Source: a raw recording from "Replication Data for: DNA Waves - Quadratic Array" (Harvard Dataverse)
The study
The authors push solutions of purified, fluorescently stained DNA by pressure through a microfluidic channel holding a square array of fixed micropillars, and film how the DNA is distributed as it flows. DNA length, concentration, buffer and pressure vary between recordings. There are no cells or enzymes.

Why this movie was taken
It is one of a series with the same DNA solution at different nominal pressures (26 to 3000 mbar among those listed); this one is 422 mbar. The sample is phage lambda DNA (48.5 kbp), 100 ng/µL in 5x TE with beta-mercaptoethanol (probably 3%). Widefield fluorescence, 10x. Grey is DNA-bound dye (YOYO-1 per the paper); brightness roughly follows local DNA amount and illumination. Pillars (pitch about 18 µm) and walls are dark. The field is probably mid-array. About 1.60 µm per pixel (inferred). The 225 consecutive raw frames are 21.0 ms apart (exposure 19 ms), from 27.62 to 32.33 s of a 60 s recording. Contrast is fixed within this movie but not comparable between movies. Single molecules are not resolved, and fluid can pass several pillars between frames. Flow direction and pressure switching times are not recorded. The excerpt was not chosen for its content and may be uneventful.

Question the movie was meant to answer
At this pressure, how is DNA fluorescence distributed among the pillars, and does the distribution change over time?

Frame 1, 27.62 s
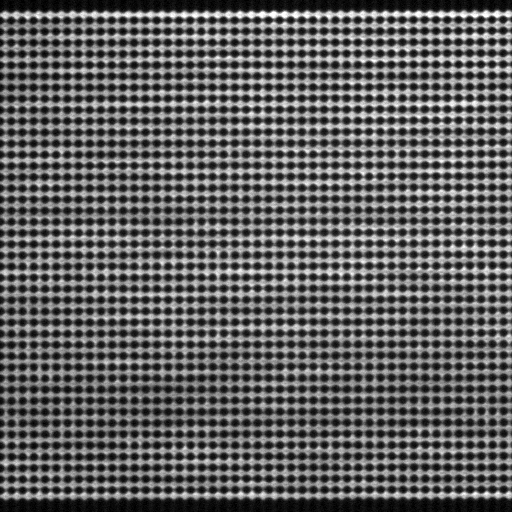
The system is a crowded solution of phage lambda DNA forced between fixed pillars. Each 48.5 kbp molecule is a flexible coil, roughly a micrometre across at rest and some 16 µm long if fully stretched, nearly one pillar pitch. At 100 ng/µL the solution is about one to two times the concentration at which lambda coils begin to overlap (50 µg/mL in PMC6465312; about 100 implied by PMC10893274), so neighbours touch and partly interpenetrate but are probably not entangled. The solution should still be elastic as well as viscous. Flow past pillars shears and stretches the coils, while Brownian motion recoils them; if stretching outpaces relaxation, elastic stress can destabilise even inertialess flow and redistribute DNA. The recording tests whether 422 mbar does this, and whether any pattern is steady.

Now the DNA fills the whole array but unevenly. The open lanes between pillar rows carry brighter and dimmer streaks several pillars long, parallel to the side walls and probably along the flow. The narrow gaps within rows look dimmer, though blur from the dark pillars contributes. In similar arrays these gaps become slow, DNA-poor pockets (PMC10893274). The outermost lanes along both walls are bright, and DNA signal is patchily lower in the lower half, where uneven illumination may contribute. No large, sharply bounded DNA-rich or depleted bands are evident. One frame cannot show whether these streaks move or persist.

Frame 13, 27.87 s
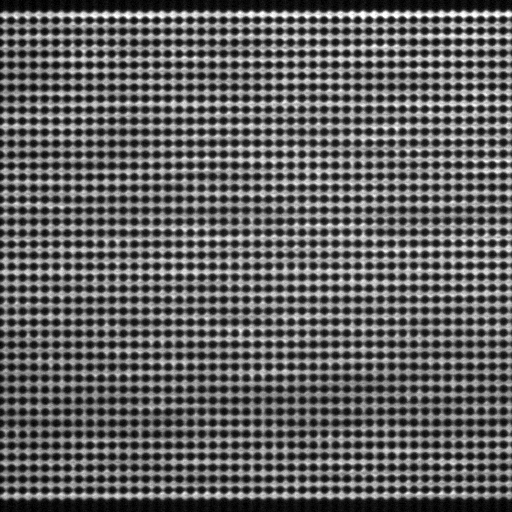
The flow carries DNA-rich streaks rapidly along the lanes, left to right, while DNA caught between successive pillars behaves quite differently. Within this quarter second, streaks shift about five pillars per 21 ms frame, near 4.2 mm/s; one in a lane just above mid-height crosses the whole field in 0.17 s. A lambda coil diffuses at roughly 0.5 µm²/s in dilute solution and slower when crowded, so diffusion would need minutes to cross one pitch. Flow must therefore be carrying the streaks, with shear and stretching of overlapping coils reshaping them on the way.

In the narrow gaps within the pillar rows, DNA signal lasts for several frames instead of being swept off. In the lower half these gaps form a regular pattern, DNA-rich about every five or six pillars, and the pattern creeps upstream at roughly 0.3 to 0.4 mm/s. That is a wave of filling and emptying, not DNA swimming against the flow. In similar arrays, vortices in these gaps build up DNA and shed it in cycles (PMC10893274), so an elastic instability is the likely cause, though stress is not seen here. No array-wide band has formed. The wall lanes stay bright and the lower half tends to be dimmer.

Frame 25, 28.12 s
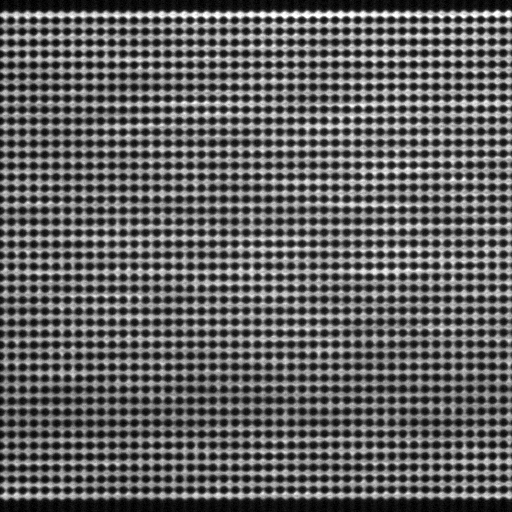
The DNA solution is still streaming through, and individual streaks keep being replaced. Right of centre, several DNA-rich streaks, some about ten pillars long, share nearby lanes at the end of the interval, but comparable streaks came and went earlier, so this looks like a passing cluster. In a mid-height lane, one streak can be followed for 20 pillars over about 80 ms, near 4.3 mm/s, so left-to-right flow no longer rests on guesswork.

At about 4.1 mm/s, the average over the lanes here, each exposure smears DNA over four or five pillars, so much of the streak length is motion blur. DNA passes a pillar in about 4 ms, while lambda coils typically need around 0.1 s or longer to relax. They should stay partly stretched from pillar to pillar, which is the condition for elastic effects.

The upstream-creeping wave in the lower gaps continues at about 0.3 mm/s. Lane DNA rushes past it more than ten times faster, so the two patterns are not the same DNA seen twice. The wall lanes stay bright and the lower region remains dimmer.

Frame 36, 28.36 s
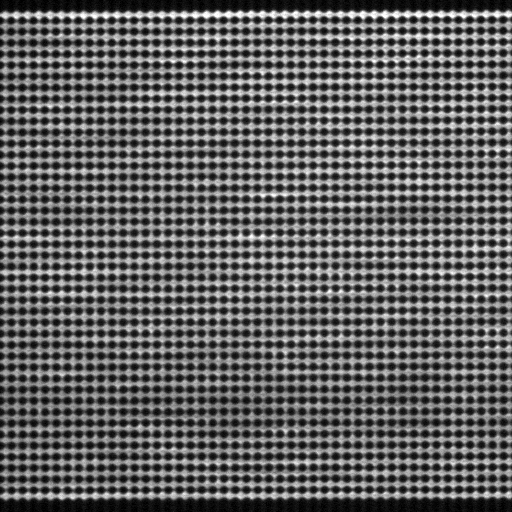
The flow has swept away the cluster of DNA-rich streaks right of centre. One of its streaks, in an upper lane, shifts ten pillars downstream in 42 ms and leaves the view, so the cluster was a passing fluctuation rather than the start of a band. Unrelated short streaks now occupy lanes near mid-array.

A strong packet in a higher lane enters at the upstream edge late in the interval and has advanced about 20 pillars by its end, near 4 mm/s. The field spans roughly 46 pillars, so its lane DNA is replaced in about a fifth of a second, slightly less than the length of this interval. Because this packet was already concentrated when it appeared, at least some of the unevenness is made upstream.

The gap DNA in the lower half does not turn over this way. Its DNA-rich pockets, still about five pillars apart, persist and shift slowly upstream through the whole exchange of lane fluid, so the pillars must be renewing the pattern locally. The bright wall lanes and dimmer lower region also survive, so they must be set by optics or geometry, or maintained by the flow.

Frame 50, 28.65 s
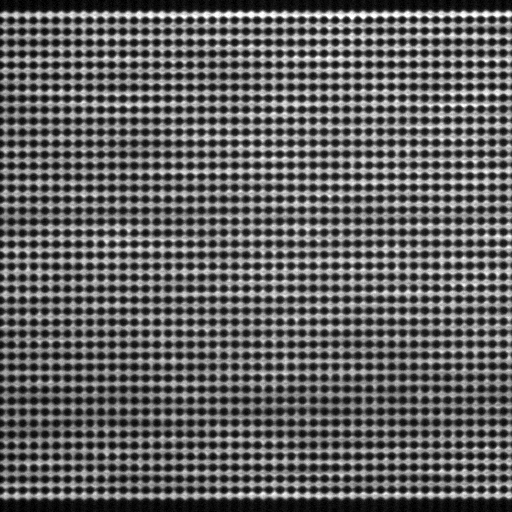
The DNA keeps flowing through as short-lived streaks in the lanes. Early in the interval, a packet near mid-height travels some 26 pillars in about 0.1 s, near 4.4 mm/s, and its excess over the lane average roughly doubles before weakening. The packet stays in its lane while gathering DNA or coming better into line with it. The strongest streaks are weaker by the end, which is within the usual fluctuation.

At this speed the Reynolds number is well below 0.1, so inertia cannot be stirring the DNA. If the gaps are about 4 µm, as in similar arrays (PMC10893274), shear is probably of order a thousand per second; with relaxation near 0.1 s, the Weissenberg number is of order a hundred, ample to stretch coils strongly. Elastic stress is therefore probably high, and it has a likely visible consequence: the wave of DNA-rich pockets in the lower gaps still creeps upstream at about 0.3 mm/s. Order is confined to single pillar rows and only weakly shared with the next row, so no array-wide band appears. The bright wall lanes and dimmer lower region persist.

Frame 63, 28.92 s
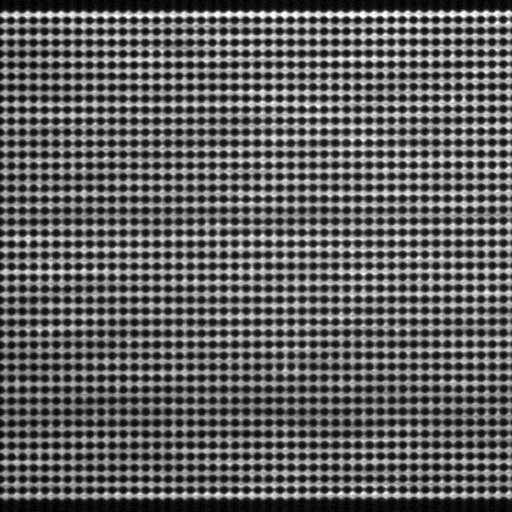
The DNA is still passing through as short-lived streaks, and the array as a whole has not changed state. Packets in several lanes, above and below mid-height, can each be followed for 27 to 30 pillars at about 3.6 to 4.6 mm/s, so neighbouring lanes share the left-to-right flow without moving in exact step.

Many packets do not keep their identity that long. Lane DNA, followed at its own speed, keeps about half its pattern after 42 ms and a quarter after 63 ms. Diffusion would move a lambda coil only about 0.2 µm in 40 ms, so flow must be dispersing them. Ordinary shear could do this, because DNA near pillars, floor and ceiling lags behind DNA mid-lane. Elastic stress in stretched, overlapping coils could also break packets up or push them sideways.

In one row of the lower third, a strongly DNA-rich group of gaps shifts several pillars upstream over about 0.2 s while lane packets stream past, part of the continuing wave. The bright wall lanes and dimmer lower region persist.

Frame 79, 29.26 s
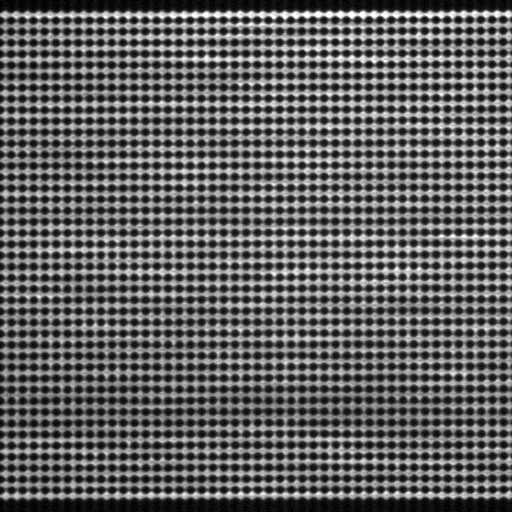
The DNA solution keeps flowing through the lanes as short-lived DNA-rich streaks. In a mid-height lane one packet is followed for 36 pillars in about 0.15 s, near 4.4 mm/s. Late in the interval, packets in two neighbouring lanes well below mid-height move downstream at about 4 mm/s. Lanes need not move in step, because packets at different depths travel at different speeds.

At the end, one DNA-rich patch right of centre spans two neighbouring lanes and the narrow gaps between pillars linking them. This is not just two streaks overlapping in blur: one of these gaps had been richer than usual for about 0.1 s, during which lane DNA moved some 20 pillars. DNA is therefore lingering in the slow space between pillars, probably in a recirculating pocket, while the lanes beside it renew.

Such pockets fill and empty throughout the lower half as part of the upstream-creeping wave. The bright wall lanes and dimmer lower region persist, so the distribution fluctuates locally without drifting overall.

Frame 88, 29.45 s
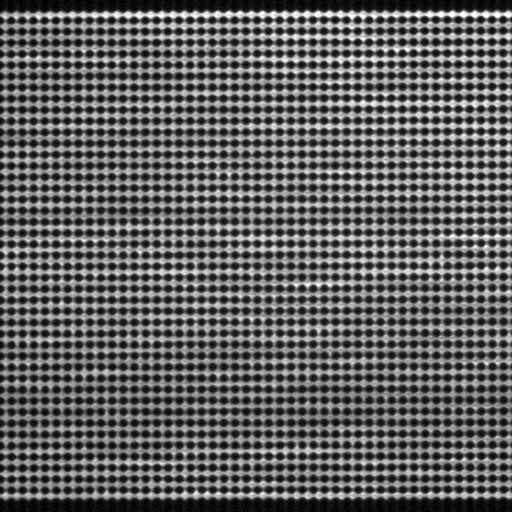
The gaps between pillars keep hold of DNA while the lanes beside them are flushed. Right of centre, the patch linking two lanes does not travel off downstream. Its lower gap empties within about 40 ms, but in the row above, a gap stays DNA-rich for about 0.13 s, and the next two gaps upstream then fill in turn. The enrichment steps upstream at roughly 0.4 mm/s, the same sense and speed as the wave across the lower half, so this patch is one crest of it.

The lanes meanwhile carry packets the other way. One right of centre moves about five pillars per frame and leaves the view; another, near the lower wall, enters at the upstream edge and advances some 18 pillars in about 80 ms. Both fit left-to-right flow near 4 to 5 mm/s.

Opposite motion of neighbouring patterns, with lane DNA running downstream, means the gap pattern is a travelling phase of filling and shedding. In other work such cycles come from vortices between pillars (PMC10893274). The bright wall lanes and dimmer lower region persist, without an array-wide band.

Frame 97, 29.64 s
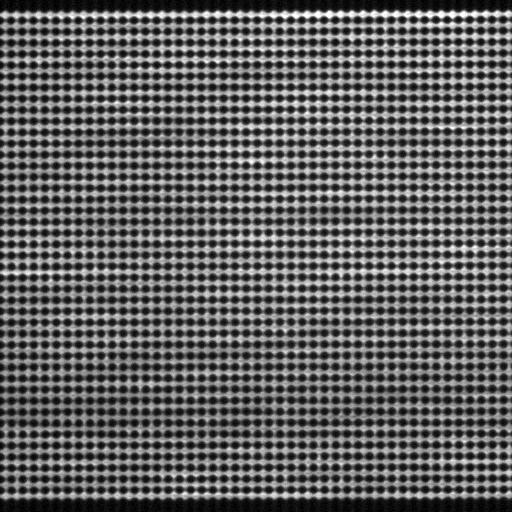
The DNA keeps passing through as short-lived streaks. By the end, a strong DNA-rich streak about eight pillars long occupies one mid-height lane at the left, upstream edge, where none stood out about 40 ms earlier. At the 4.3 mm/s measured in the lanes here, flow would bring in about ten pillars' worth of fluid in that time, so this DNA entered already concentrated. Some unevenness therefore comes from upstream, though elastic stress there could have made it.

Other packets cross the view at the same speed: one below mid-height covers 20 pillars in four frames and leaves, and one in an upper lane comes in from the upstream edge.

In the lower half the wave in the gaps continues upstream near 0.3 mm/s, and the lowest rows now fluctuate a little more strongly than before, as if more of their pockets had joined the cycle. The bright wall lanes and dimmer lower region persist, and no array-wide band forms.

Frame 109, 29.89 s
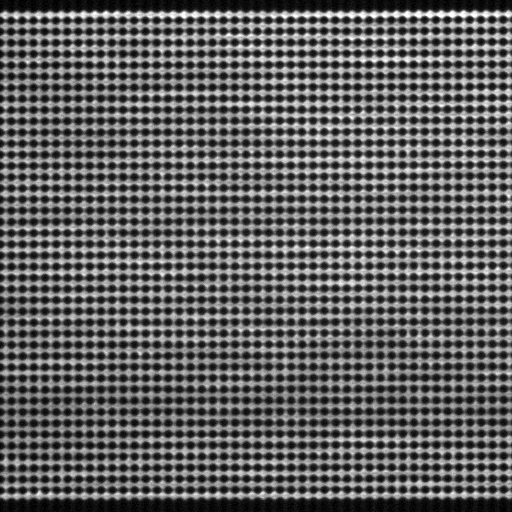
The flow carries DNA along one mid-array lane as a short train of packets. The concentrated streak that entered upstream is seen in the same lane just past mid-array about 80 ms later, roughly 24 pillars on, near 5 mm/s, and can be followed in between; over its whole crossing it averages about 4.5 mm/s. A second packet follows some ten pillars behind and leaves about 60 ms after the first. Signal that seems to linger or lurch in this lane is therefore one packet replacing another under steady flow. The lane then goes quiet, so the supply came as a burst rather than a lasting feed.

Elsewhere, a packet in a lower lane moves some 25 pillars in about 0.1 s, also near 4.3 mm/s.

The wave in the lower gaps continues upstream near 0.35 mm/s, with strong pockets now in the lowest rows toward the downstream side. The brief lane burst does not visibly interrupt it, which suggests that the gap cycle is set by the local flow around pillars more than by individual packets. The bright wall lanes and dimmer lower region persist.

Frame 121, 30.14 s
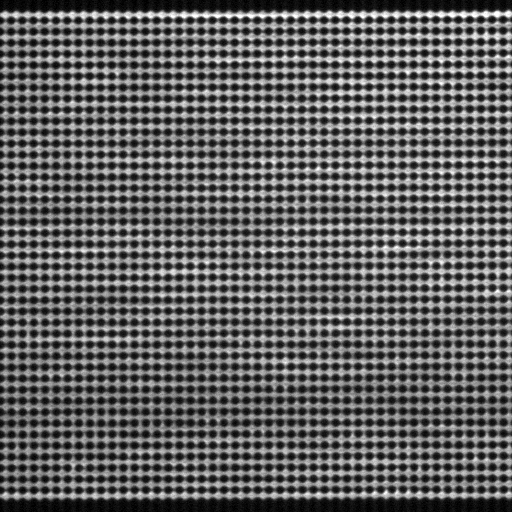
The flow keeps supplying DNA-rich packets, and by the end one lane near mid-height carries three separate segments, roughly 17 pillars apart. Each moves downstream at about four or five pillars per frame, so this is a train passing through rather than one slow packet. It is probably a chance sequence: at a fixed place lane DNA loses nearly all memory within about 60 ms and shows no preferred return near 80 ms.

The most lasting DNA is in the narrow gaps of the lower rows, toward the downstream side. Individual pockets there stay 40% or more above their average for up to about 0.15 s, while the lane fluid beside them is exchanged many times, and the pattern still creeps upstream at nearly 0.4 mm/s. DNA is therefore accumulating and being released between pillars. A small patch right of centre, just above mid-height, brightens more briefly in the same way.

These pockets remain linked along rows and only weakly across them, so no array-wide band forms. The bright wall lanes and dimmer lower region persist.

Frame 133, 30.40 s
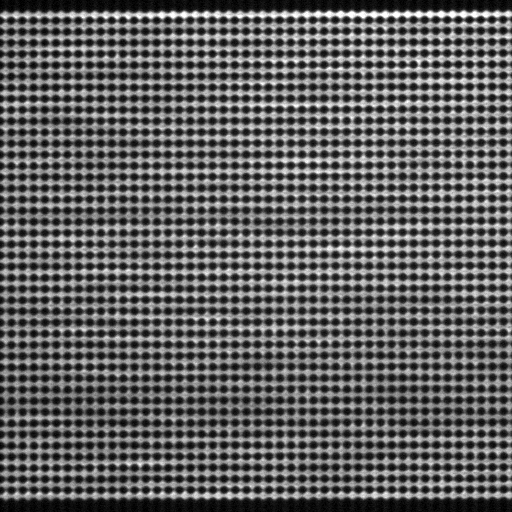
The lanes keep carrying separate DNA-rich packets downstream. Soon after the interval begins, a streak near mid-array reappears about nine pillars downstream in its own lane 42 ms later and then leaves the view, near 4.1 mm/s. In the mid-height lane with the three segments, signal seen at intervals can seem to step upstream, but frame by frame every packet in it moves downstream. The retreat is only one packet taking the place of another.

The genuine upstream motion lies in the narrow gaps of the lower half, where DNA-rich pockets still shift from pillar to pillar against the flow at about 0.4 mm/s. The two motions differ in both direction and speed, so lane packets do not make the gap wave simply by passing.

The small patch in the gaps just above mid-height vanished within 40 ms. Pockets do not all last equally: most strong ones stay bright for about 60 to 100 ms, which fits shedding at irregular times around a common cycle. The bright wall lanes and dimmer lower region persist, with no array-wide band.

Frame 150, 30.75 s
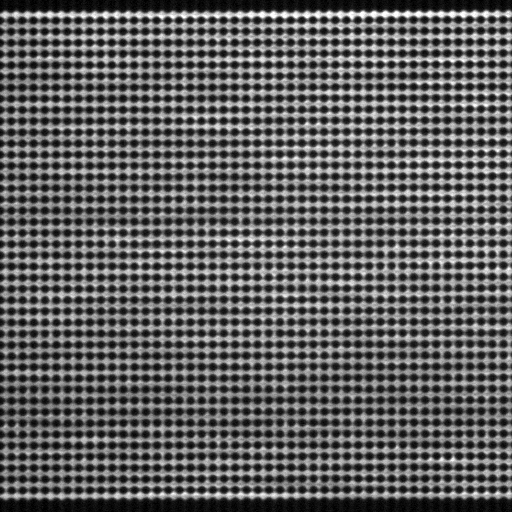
The flow is still carrying DNA-rich streaks through the lanes. In the upper right, lanes receive one packet after another, so signal that seems to fall back upstream between views is a later packet, as in the mid-height lane earlier. A clear single packet below mid-height covers 26 pillars in about 0.1 s, near 4.4 mm/s.

Late in the interval, several upper lanes look DNA-rich together near the right edge, and their packets run side by side, about five pillars per frame, out of view within some 60 ms. They were brought in together by the flow rather than bound into a standing band, and the coincidence may be chance. Another packet in the lower half appears at the upstream edge and advances some 20 pillars in about 0.1 s, so it entered already concentrated, which favours patchiness made upstream.

In the lower gaps the pattern keeps moving upstream at about 0.4 mm/s. The wave is barely detectable in the upper gaps, where lane flow is about 10% faster. Why it favours the lower half is not shown; small differences in pillar shape or depth could matter. The bright wall lanes and dimmer lower region persist.

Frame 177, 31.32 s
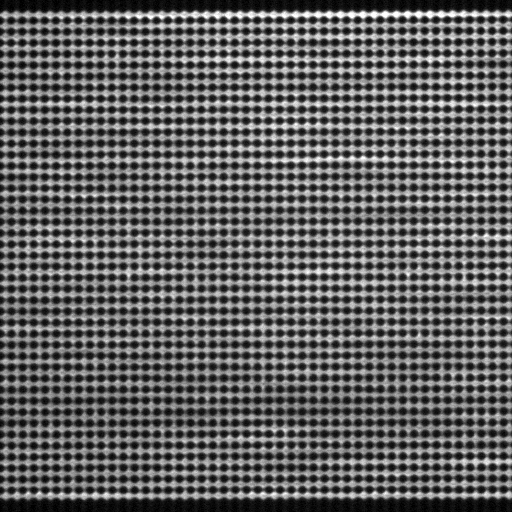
The flow has replaced the lane DNA in view about three times, yet the array keeps the same state. A particularly strong packet below mid-height, over 20% above its lane average, enters at the upstream edge and travels 38 pillars in about 0.13 s, near 4.6 mm/s; another in an upper lane moves slightly faster. DNA-rich streaks in the lower right half come and go without linking up.

By the end, a strong streak about eight pillars long fills one upper lane right of centre. That lane held a shorter streak slightly upstream at the start, but given the turnover these are separate packets, and chance recurrence among many lanes is enough to explain it.

Through all of this the lower gaps continue their cycle, with DNA-rich pockets about five pillars apart and the pattern creeping upstream near 0.33 mm/s. It has outlasted several complete exchanges of lane fluid, so it must be regenerated in place. Small patches near mid-height that touch neighbouring lanes are pockets of this kind, rich for several frames; whether DNA passes through them from lane to lane is not shown. The bright wall lanes and dimmer lower region persist.

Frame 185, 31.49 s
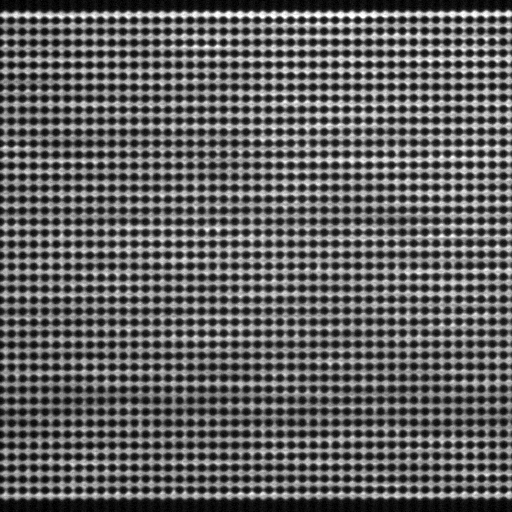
The flow carries a DNA-rich packet down one upper-right lane in an especially clear run. In successive frames 21 ms apart, the streak enters right of mid-array, then moves some five or six pillars rightward at each step until it reaches the edge. Its equal steps in one lane give left-to-right flow near 4.5 mm/s.

At that speed, each exposure smears DNA over about five pillars. Since the streak is about that long, the packet may really be compact. Passing a pillar takes about 4 ms, so stretched coils would have little time to relax.

The strong streak seen at the start moves on downstream, weakens within about 40 ms and is then lost, as shear would predict. Weaker packets follow in the same lane.

In the lower gaps, the upstream-creeping pattern persists near 0.3 mm/s, although it is patchier in some rows, where crests fade and re-form. No array-wide band forms, and the bright wall lanes and dimmer lower region persist.

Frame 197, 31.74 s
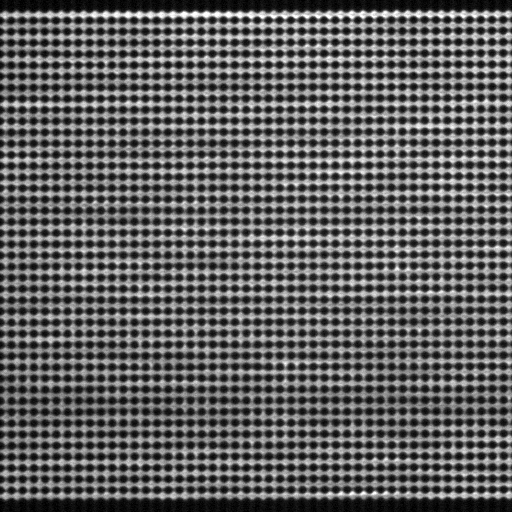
The flow again sends DNA-rich packets down individual lanes. In an upper lane, a streak moves eight pillars downstream in about 40 ms, near 3.4 mm/s, while below mid-height another enters at the upstream edge and reaches the far side within about 0.17 s, near 4.6 mm/s. Such a spread is expected if packets lie at different depths. Where two or more DNA-rich segments share one lane they run downstream as a train. A patchy supply or elastic modulation upstream could make it.

The lower wall lane also carries packets: a modestly DNA-rich one travels along it toward the downstream edge at about 4 mm/s. The wall lane's lasting brightness may still be partly geometric, but DNA there moves and fluctuates as in the interior.

The wave in the lower gaps continues upstream near 0.35 mm/s, with crests that can be followed past several pillars, and the lower region remains dimmer.

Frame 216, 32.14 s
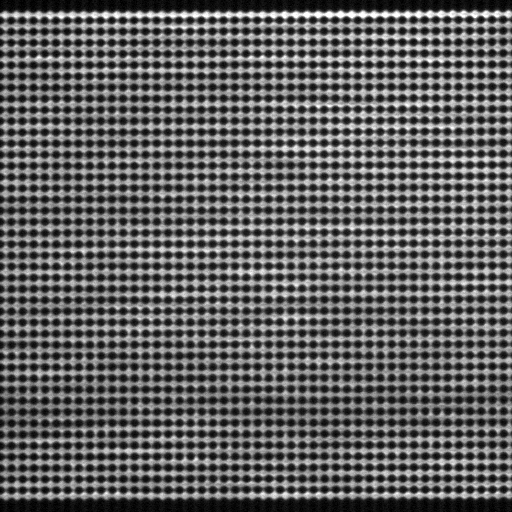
The flow exchanged the lane DNA in view about twice over this interval, yet the array is still filled by short-lived streaks. The enrichment in the lower wall lane did not last: it was carried on out of view within about 60 ms rather than accumulating along the wall.

Late in the interval, a DNA-rich streak in an upper lane left of mid-array advances about 11 pillars in some 60 ms and a few more in the next frame, averaging about 3.3 mm/s. It is slower than the lane average of 4.1 mm/s, perhaps because it lies nearer the floor or ceiling. In a mid-height lane another packet crosses the field at about 4.5 mm/s in the same period, so slow and fast packets coexist.

The gaps in the lower half still alternate between DNA-rich and DNA-poor about every five pillars, and the alternation drifts upstream near 0.3 mm/s. Whether the lane packets and the gap cycle share one elastic origin remains open. The bright wall lanes and dimmer lower region persist, with no array-wide band.

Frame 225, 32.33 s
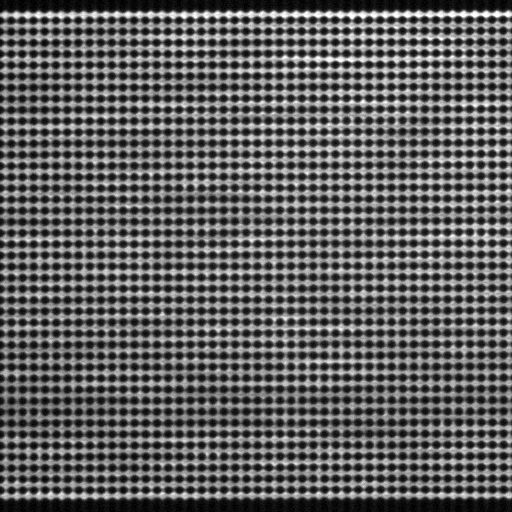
The flow carries both DNA-rich and DNA-poor fluid downstream, and the excerpt ends with the array in the state in which it began. Below mid-height, a DNA-rich streak in one lane advances some 22 pillars in about 0.1 s, near 3.7 mm/s, and lengthens. Shear may be drawing it out, though a following packet contributes. A dimmer patch two or three lanes deep moves rightward from the upstream edge toward mid-array over about 80 ms, near 3.4 mm/s. It entered already depleted, again pointing to unevenness made upstream without excluding elastic fluctuations there.

The strong upper-lane streak at the end follows an earlier packet in the same lane, and both move downstream.

The lower gaps are still cycling. Over these 4.7 s, at a period near 0.3 s, they went through roughly 15 cycles of filling and emptying, with the pattern always creeping upstream and no sign of growing or dying out. At 422 mbar the DNA is therefore in a statistically steady state that contains a local, row-bound wave, without an array-wide band or overall drift. The bright wall lanes and dimmer lower region persist.

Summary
Pressure drives an overlapping, probably unentangled solution of lambda DNA through the pillar array. Packets in the lanes move left to right at about 4.3 mm/s on average (most lanes 4.0 to 4.5), so DNA passes a pillar in about 4 ms, faster than stretched coils should relax (0.1 s or more, from other work). High elastic stress is therefore likely, though coil stretching and stress were not seen.

DNA behaved differently in two places. In the lanes it ran as short-lived streaks from 27.62 s on: a cluster right of centre at 28.12 s was gone by 28.36 s, a concentrated packet entered upstream at 29.64 s and crossed with a second behind it by 29.89 s, a clear run came by 31.49 s, and a depleted patch travelled downstream by 32.33 s. In the narrow gaps between successive pillars DNA lingered, typically for 60 to 100 ms. In the lower half these DNA-rich pockets lay about five to six pillars (roughly 100 µm) apart, and their pattern crept upstream at 0.3 to 0.4 mm/s with a period near 0.3 s, throughout the 4.7 s. The enrichment spanning gaps at 29.26 s, which moved upstream by 29.45 s, was one such crest.

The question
At 422 mbar, DNA fills the array unevenly, as brighter and dimmer streaks a few to about ten pillars long (partly motion blur) in the lanes, with usually dimmer gaps. Locally the distribution changes within tens of milliseconds; overall it is statistically steady. There is no array-wide band and no overall drift from 27.62 to 32.33 s, but there is a small-scale travelling wave in the gaps of the lower half, coherent along single pillar rows and only weakly linked to the next row. The 26 mbar recording of the same solution shows no such spacing or drift, which fits a flow-driven elastic instability. The movie does not measure stress, so this remains an inference. Wall lanes are about 15 to 30% brighter than their neighbours here but at most about 6% at 26 mbar, so flow probably contributes to them. The lower region is dim in both, so that is probably largely optical.

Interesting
1. The gap wave moves upstream while the lanes run downstream more than ten times faster. In similar arrays, vortices between pillars accumulate and shed DNA, and strong coupling between them gives device-scale waves (PMC10893274); this may be an early, row-bound form. The motion is well supported; the mechanism is open. Higher magnification, bead tracking and a Newtonian control of equal viscosity would test it.

2. The wave is strong from about mid-height to the lower wall and nearly absent above, where lane flow is about 10% faster. A small asymmetry in depth, pillar shape or distance from onset could select one side. Confidence in the pattern is high and in any cause low. Reversing the flow, or stepping the pressure around 422 mbar, would help.

3. Packets often enter already concentrated (28.36, 29.64, 30.75, 31.32 s) or depleted (by 32.33 s), and streak contrast hardly changes across the view, so most lane unevenness is made upstream. Incomplete mixing or shedding from upstream pillars could both do this. Lanes show no preferred recurrence near 80 ms; repeated packets are mostly chance trains. Filming from the inlet onward would show where the packets form.

